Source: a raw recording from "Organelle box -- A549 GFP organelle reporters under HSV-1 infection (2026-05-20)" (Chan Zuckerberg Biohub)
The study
Live A549 human lung adenocarcinoma cells, each well carrying one GFP-tagged organelle marker, are left uninfected or infected with mCherry-tagged herpes simplex virus 1 (HSV-1) at MOI 3 and filmed on a spinning-disk confocal.

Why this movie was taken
It is one of 15 infected fields with this marker (well B3); 9 uninfected fields (well A3) are the control. The collection pairs organelle reporters with label-free imaging during infection. Nobody chose this field for what it shows. Four panels show one field: top left, GFP-LAMP1 (lysosome marker), a maximum projection that may not span the whole cell depth; top right, label-free phase, one plane; bottom left, viral mCherry, which fills infected cells, one plane; bottom right, Hoechst (DNA), one plane. There are 8 frames, at 0, 3, 6, 9, 12, 15, 18 and 21 h after virus was added; 0.349 µm per pixel. Cells can move, divide or detach unseen between frames. Fluorescence is reduced in size, with fixed contrast and gamma 0.7; the brightest parts can saturate. Bleaching, drift and focus are uncorrected. Fields of one well may overlap and are not independent replicates.

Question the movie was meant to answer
Do the LAMP1 signal, cell shape, viral mCherry and DNA stain change over 21 h after virus is added, and if so when and in which cells?

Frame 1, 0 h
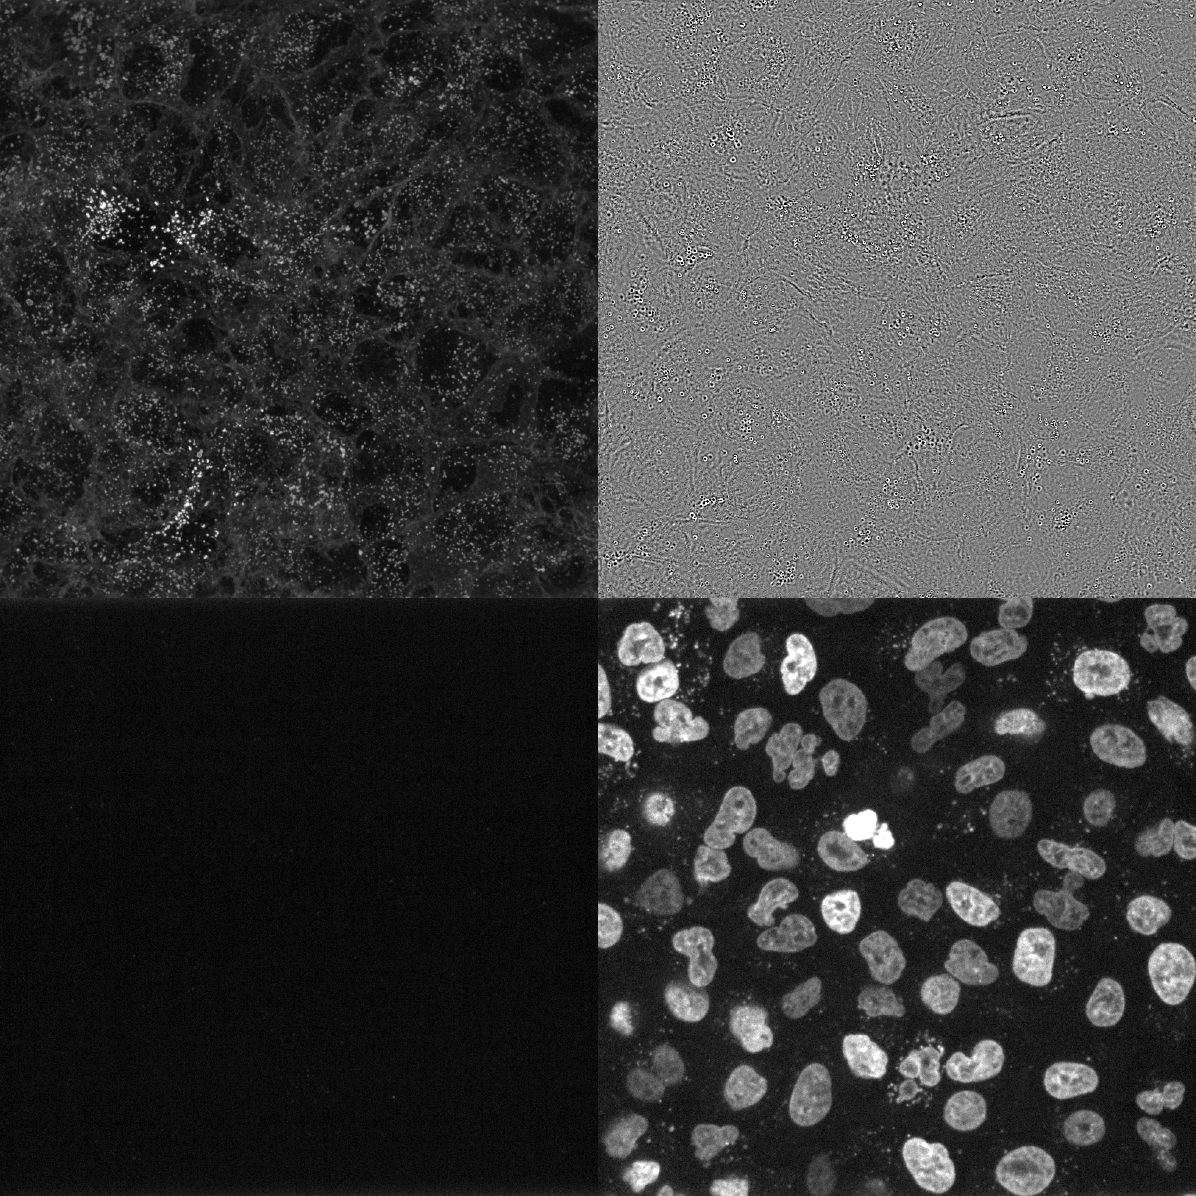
These A549 cells form a near-confluent epithelial sheet, and the movie asks how their degradative compartment and nuclei fare as HSV-1 takes over. LAMP1 is a heavily glycosylated membrane protein of late endosomes and lysosomes, which digest endocytosed and autophagic cargo and move along microtubules. In other work, HSV-1 capsids travel those microtubules to the nucleus, where the virus transcribes and replicates its DNA, pushes host chromatin toward the rim and shuts down host protein synthesis; new virions then acquire their envelopes from cytoplasmic membranes.

At 0 h the cells have not yet expressed detectable virus: mCherry is at background everywhere, as expected before viral genes are translated, so this cannot tell us which cells virus has reached. Lysosomes are small, separate puncta spread through the cytoplasm around dark nuclear areas, while fainter LAMP1 outlines cell borders, probably reporter at the plasma membrane. A few cells carry much brighter puncta, perhaps from higher reporter expression. Phase shows flat, spread cells with clusters of refractile granules, possibly lipid droplets or vesicles. Most nuclei have textured chromatin and dark, nucleolus-like gaps. Several are lobed, and a very bright condensed body and a fragmented nucleus suggest some cells were already abnormal or dying, so such forms later need not be viral.

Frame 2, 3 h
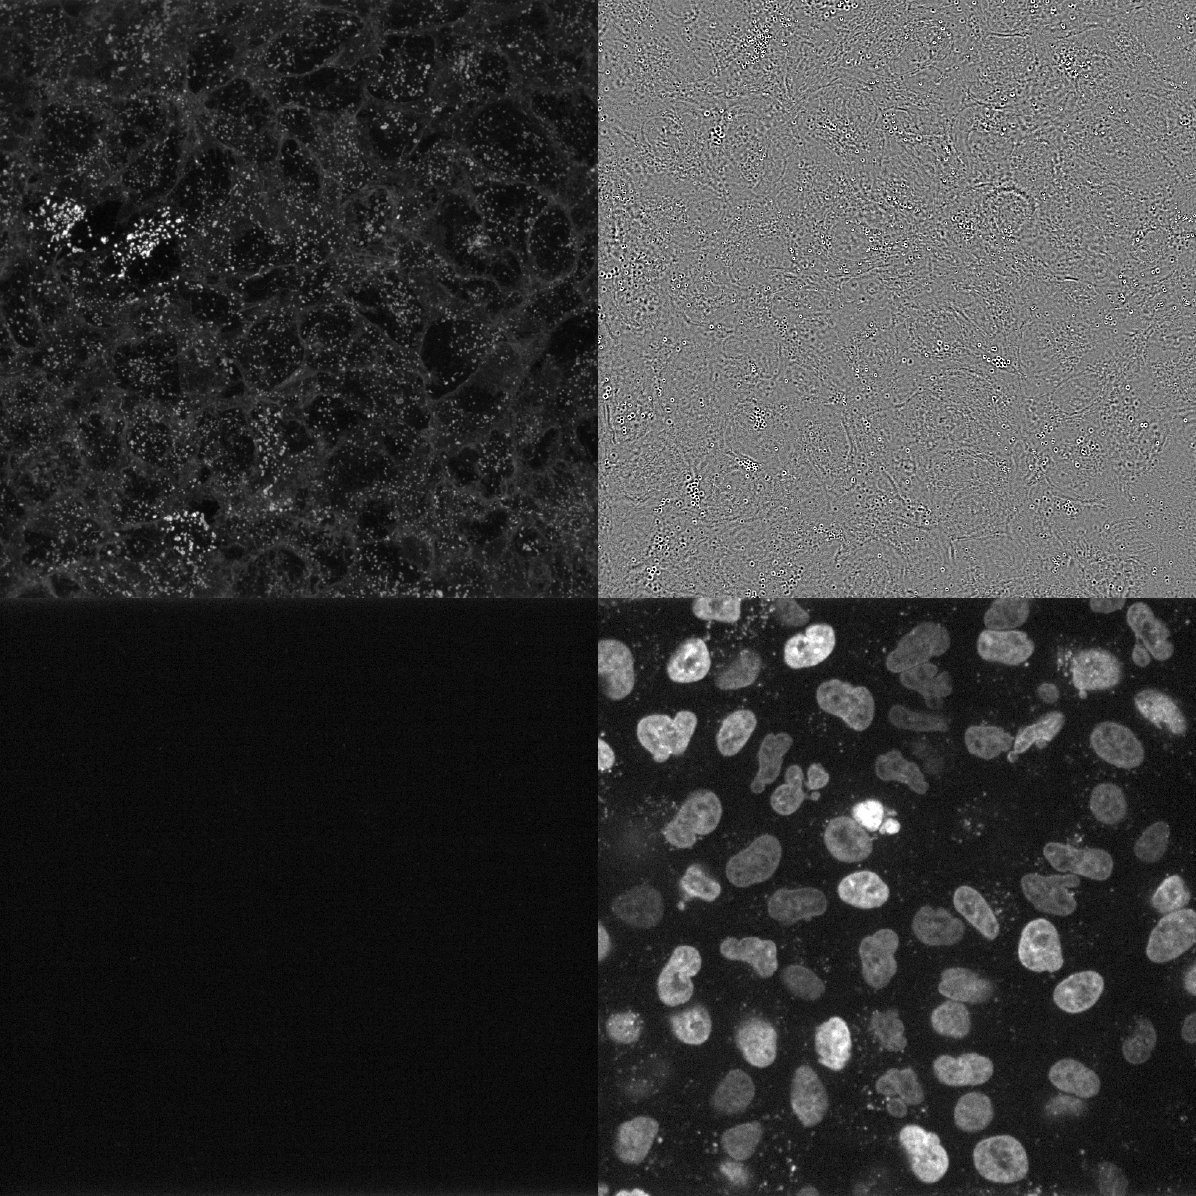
The cells remain in a pre-reporter stage: mCherry is still at background throughout the sheet. That does not mean virus is absent. In other work, HSV-1 capsids reach the nucleus and immediate-early genes are transcribed within the first few hours, but the mCherry must still accumulate and mature before it can be seen.

The sheet stays close-packed and motile, since nuclei have shifted and changed outline while most keep recognisable neighbours, and no cell-free gap has opened. Lysosomes are still mainly scattered puncta. The two neighbouring cells with the brightest LAMP1 have moved, but their clusters keep nearly the same spread (about 5 and 8 µm before, 7 and 9 µm now), so their lysosomes have neither gathered nor dispersed. LAMP1-lined borders stand out more clearly around some cells, perhaps because cell shape or focus changed.

Many nuclei stain somewhat fainter with less distinct gaps, but they show no consistent marginated chromatin; bleaching, dye loss or focus could explain this. The condensed body persists beside the same nucleus, consistent with a cell already dead at the start.

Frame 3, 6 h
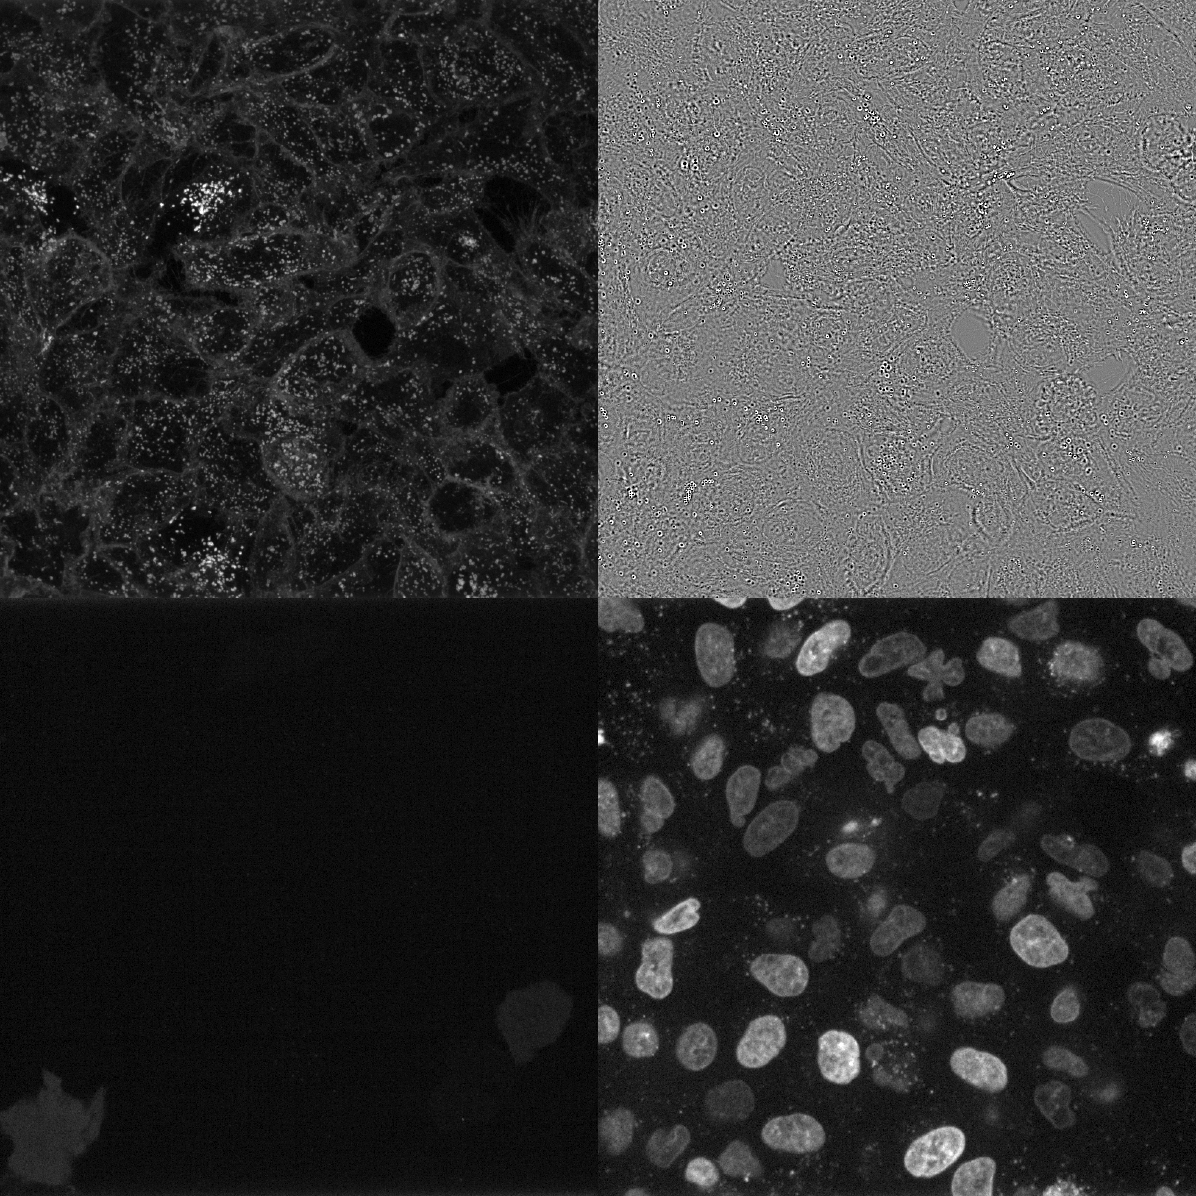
Infection has become visible: two well-separated cells now carry faint, cell-filling mCherry, so viral gene expression has produced enough mature reporter to detect, and three more, two of them adjoining one of the first, sit barely above background. Dark neighbours may be uninfected or simply slower; at MOI 3 most should receive virus, but particle dose and timing vary between cells. In Vero cells at MOI 5, onset differed by more than 3 h between cells [PMC5671993].

The sheet is also loosening. Smooth, cell-free gaps have opened over almost 1% of the field, matching LAMP1-free holes, and some cells look rounder and more granular, with LAMP1-lined borders. One gap adjoins an mCherry-positive cell but others do not, so retraction may precede detectable reporter. Sparser uninfected fields were closing their gaps by this time, so ordinary motility alone is an unlikely cause.

Lysosomes stay mostly punctate, but one barely positive cell holds few LAMP1 puncta, and its nucleus already has a thin Hoechst rim around a dim interior, an early candidate for chromatin displaced by a viral replication compartment. Other nuclei are fainter and smoother, many in mCherry-dark cells, so focus or dye loss could contribute. The older condensed body is reduced to blurred fragments, while another compact, bright DNA body has appeared elsewhere, possibly a dying cell.

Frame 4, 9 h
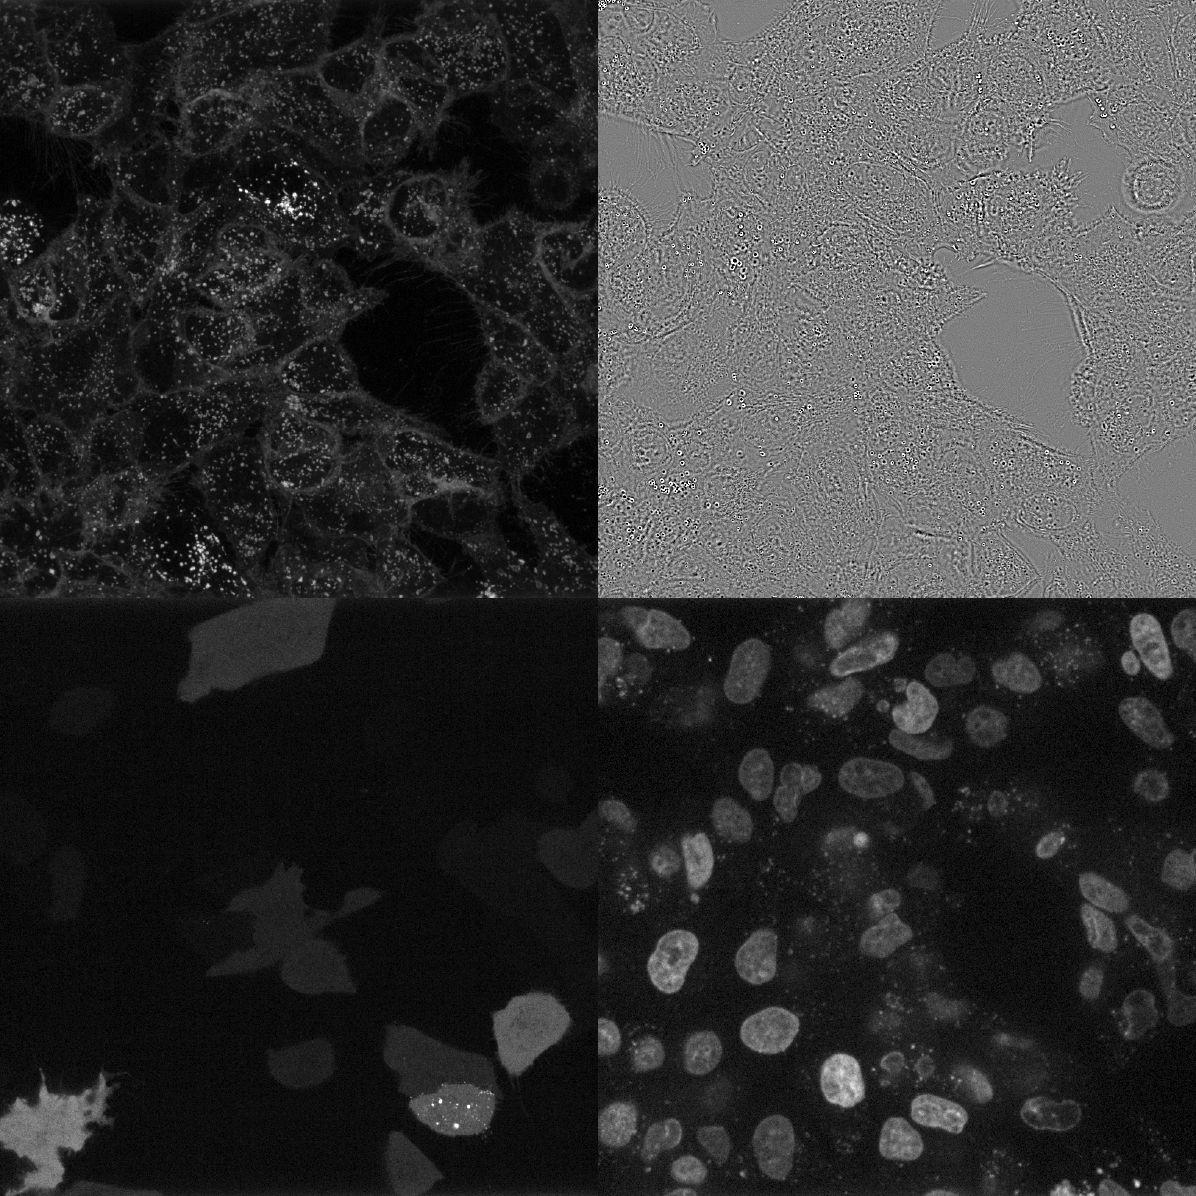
Viral gene expression now spreads through the sheet over time rather than in one synchronized burst. The two cells that were faint at 6 h are much brighter, and more than ten others carry weak to moderate mCherry. Many of these are probably slower first-round infections, though secondary spread cannot be excluded. One cell that was barely positive at 6 h has overtaken most others and now holds bright mCherry specks, perhaps reporter aggregates or virus-related assemblies. Its nucleus keeps a distinct chromatin rim around a dim interior, so this is the clearest candidate yet for displacement of host DNA by a viral replication compartment, which in other cells drives chromatin to the nuclear edge as it expands [PMC6832731].

Adhesion is failing or the cells are contracting: gaps have grown from under 1% to about 9% of the field, crossed by fine LAMP1-labelled threads that are probably retraction fibres, and one cell has rounded beside a gap. Uninfected fields closed gaps over the same hours. Some gap edges belong to mCherry-positive cells, but others are very faint or dark, while a bright polygonal infected cell stays spread. Reporter level therefore does not predict retraction.

Lysosomes remain dispersed puncta in most positive cells, without collapse toward the nucleus. The speckled cell is the exception, with almost none left beside well-filled neighbours, so advanced infection may deplete or dim this compartment.

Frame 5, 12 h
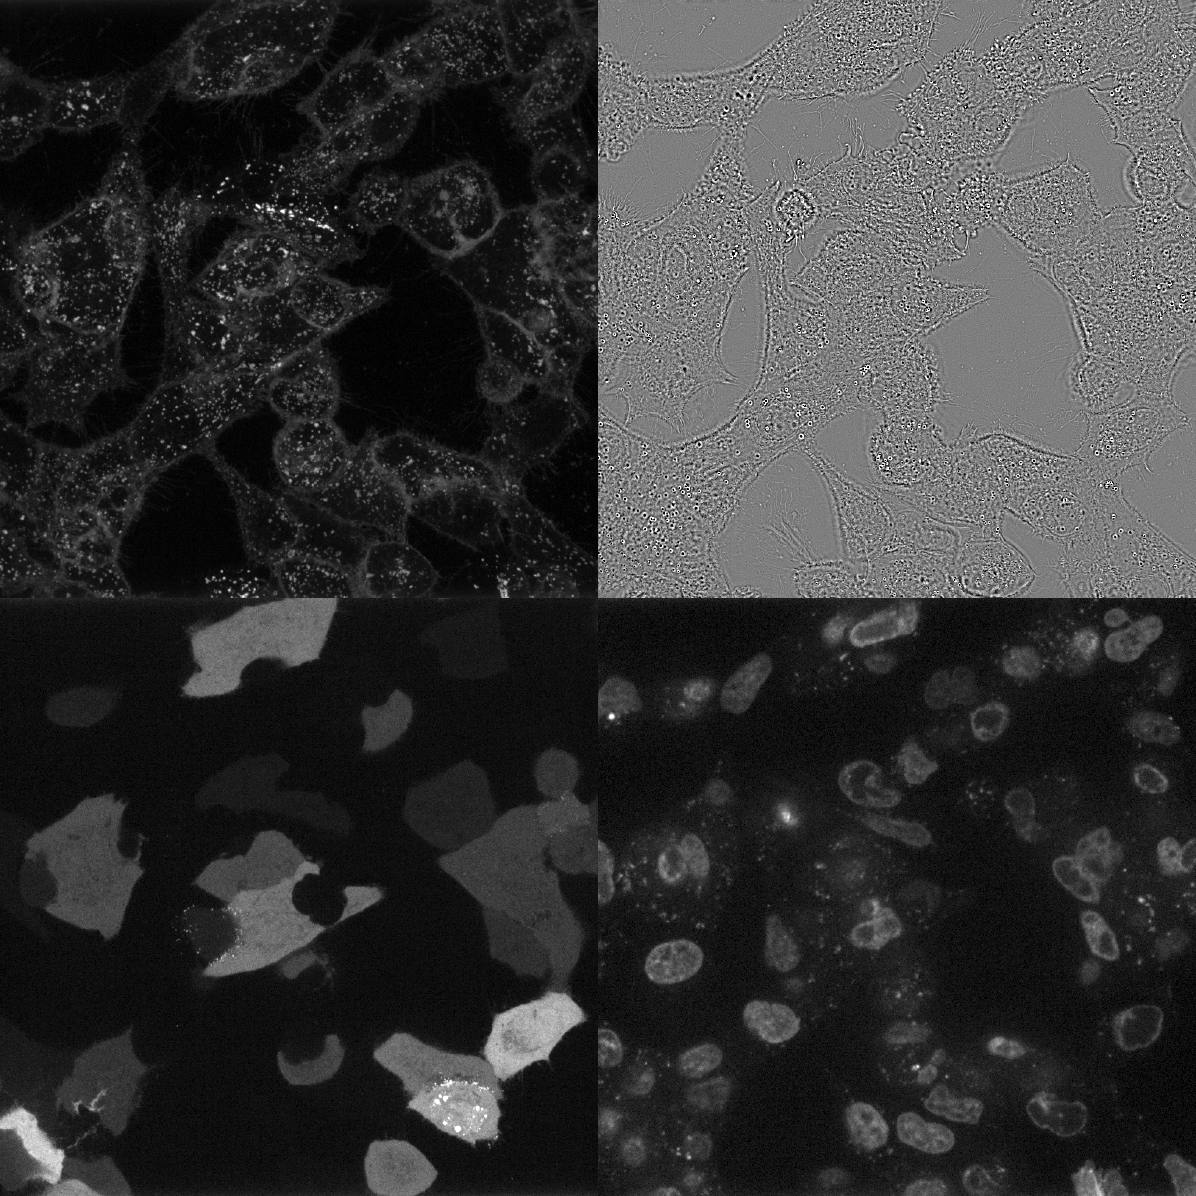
Most visible cells are now in productive viral gene expression: more than twenty carry mCherry, and cells barely detectable at 9 h have brightened strongly. Levels still differ widely, fitting staggered infection.

Nuclear change now tracks the reporter. Several mCherry-positive cells have hollow nuclei with a thin Hoechst rim, including the brightest spread cell and the speckled cell, whereas several mCherry-dark cells keep evenly textured chromatin. This strengthens the case that viral replication compartments are displacing host DNA, although no viral DNA label shows them directly.

The sheet has retracted into connected strands as gaps merged over about a fifth of the field. Both bright and dark cells border them, so death or shared stress may contribute. Some positive cells are now indented by a darker neighbour: the central one wraps around a dark oval that LAMP1 outlines as another cell. One small, rounded cell with condensed DNA and little mCherry is probably dying. Reporter specks have increased in the speckled cell and appear along another cell's border, perhaps aggregates or virus-related material.

Lysosomes remain dispersed but are becoming fewer and slightly coarser: puncta per cell area have fallen by a third since 0 h, while uninfected cells hold theirs steady, so bleaching is an unlikely cause. The brightest cluster is stretched into a line, probably because its cell elongated.

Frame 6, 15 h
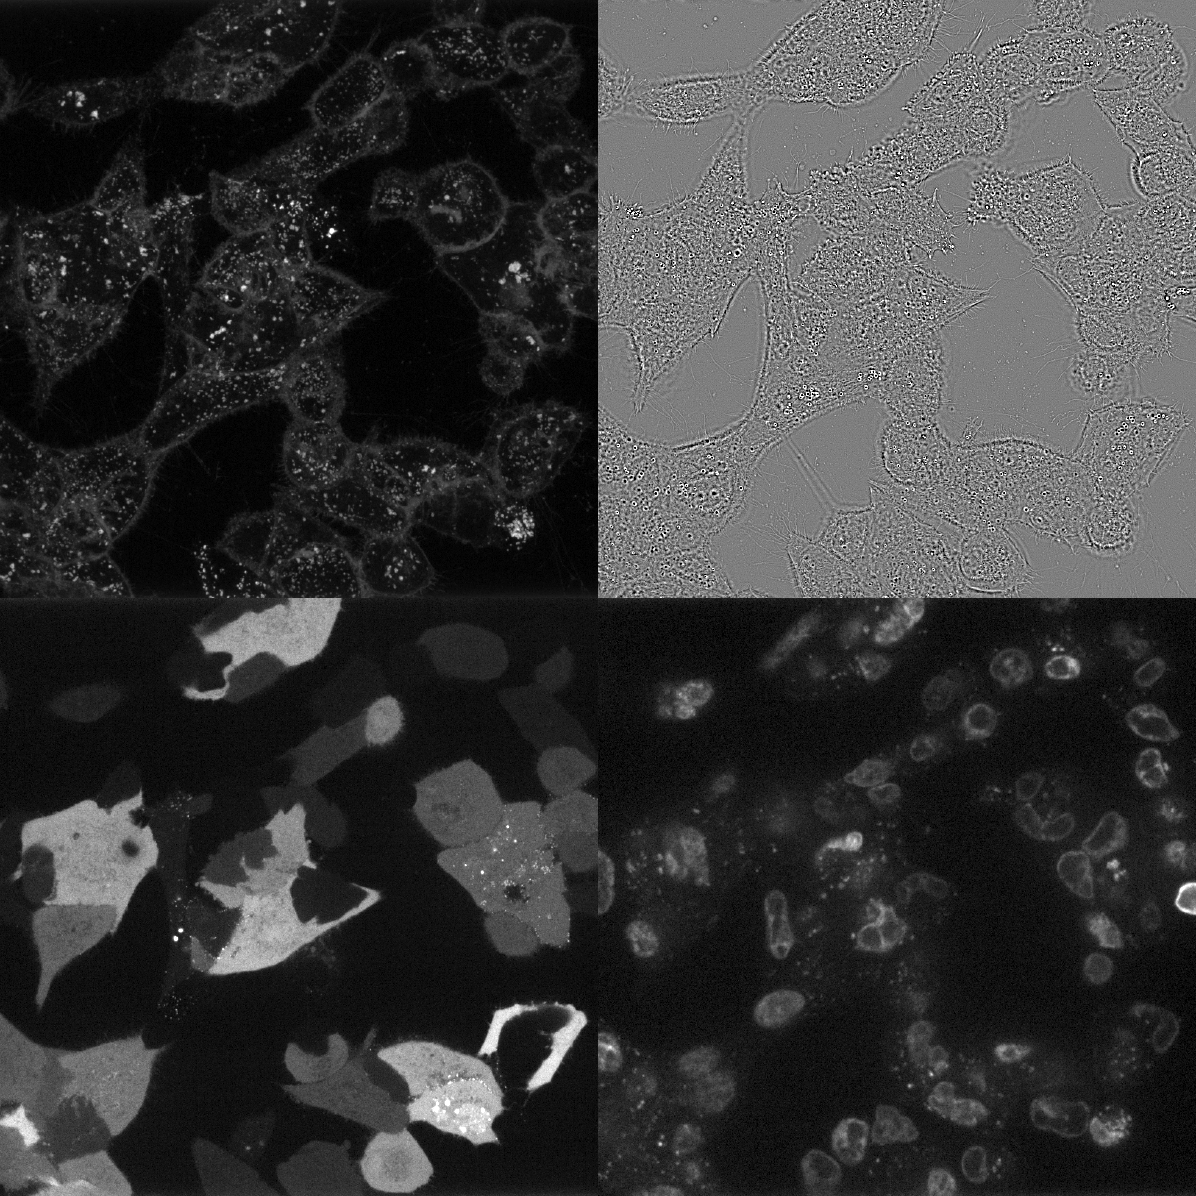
Viral expression is still climbing: established mCherry cells at the left and centre have brightened, and further cells have become faintly positive. Specks now stud the right-hand infected cell and a dim, elongated cell beside the central group, as if infected cells enter this stage at different times.

The brightest cell has changed abruptly from a filled polygon to an open mCherry arch around a dark oval. LAMP1 outlines that oval as a whole, puncta-filled cell, and the infected cell's hollow nucleus is now bent into a crescent along it. A dark neighbour has therefore probably moved over, under or into it, as at the central cell's enlarged notch; leakage of soluble mCherry is less likely while the arch stays bright.

Lysosomes are coarsening further in a few cells. The speckled right-hand cell holds large LAMP1 bodies that coincide with small DNA fragments, probably engulfed debris, whereas its mCherry specks lie apart from them. A rounded, mCherry-dark cell combines fragmented DNA with packed LAMP1 granules, probably dying. Hollow nuclei are now common, and in the central group a compact, bright DNA body suggests another death. The bridge between central and right-hand groups has parted, so detachment continues.

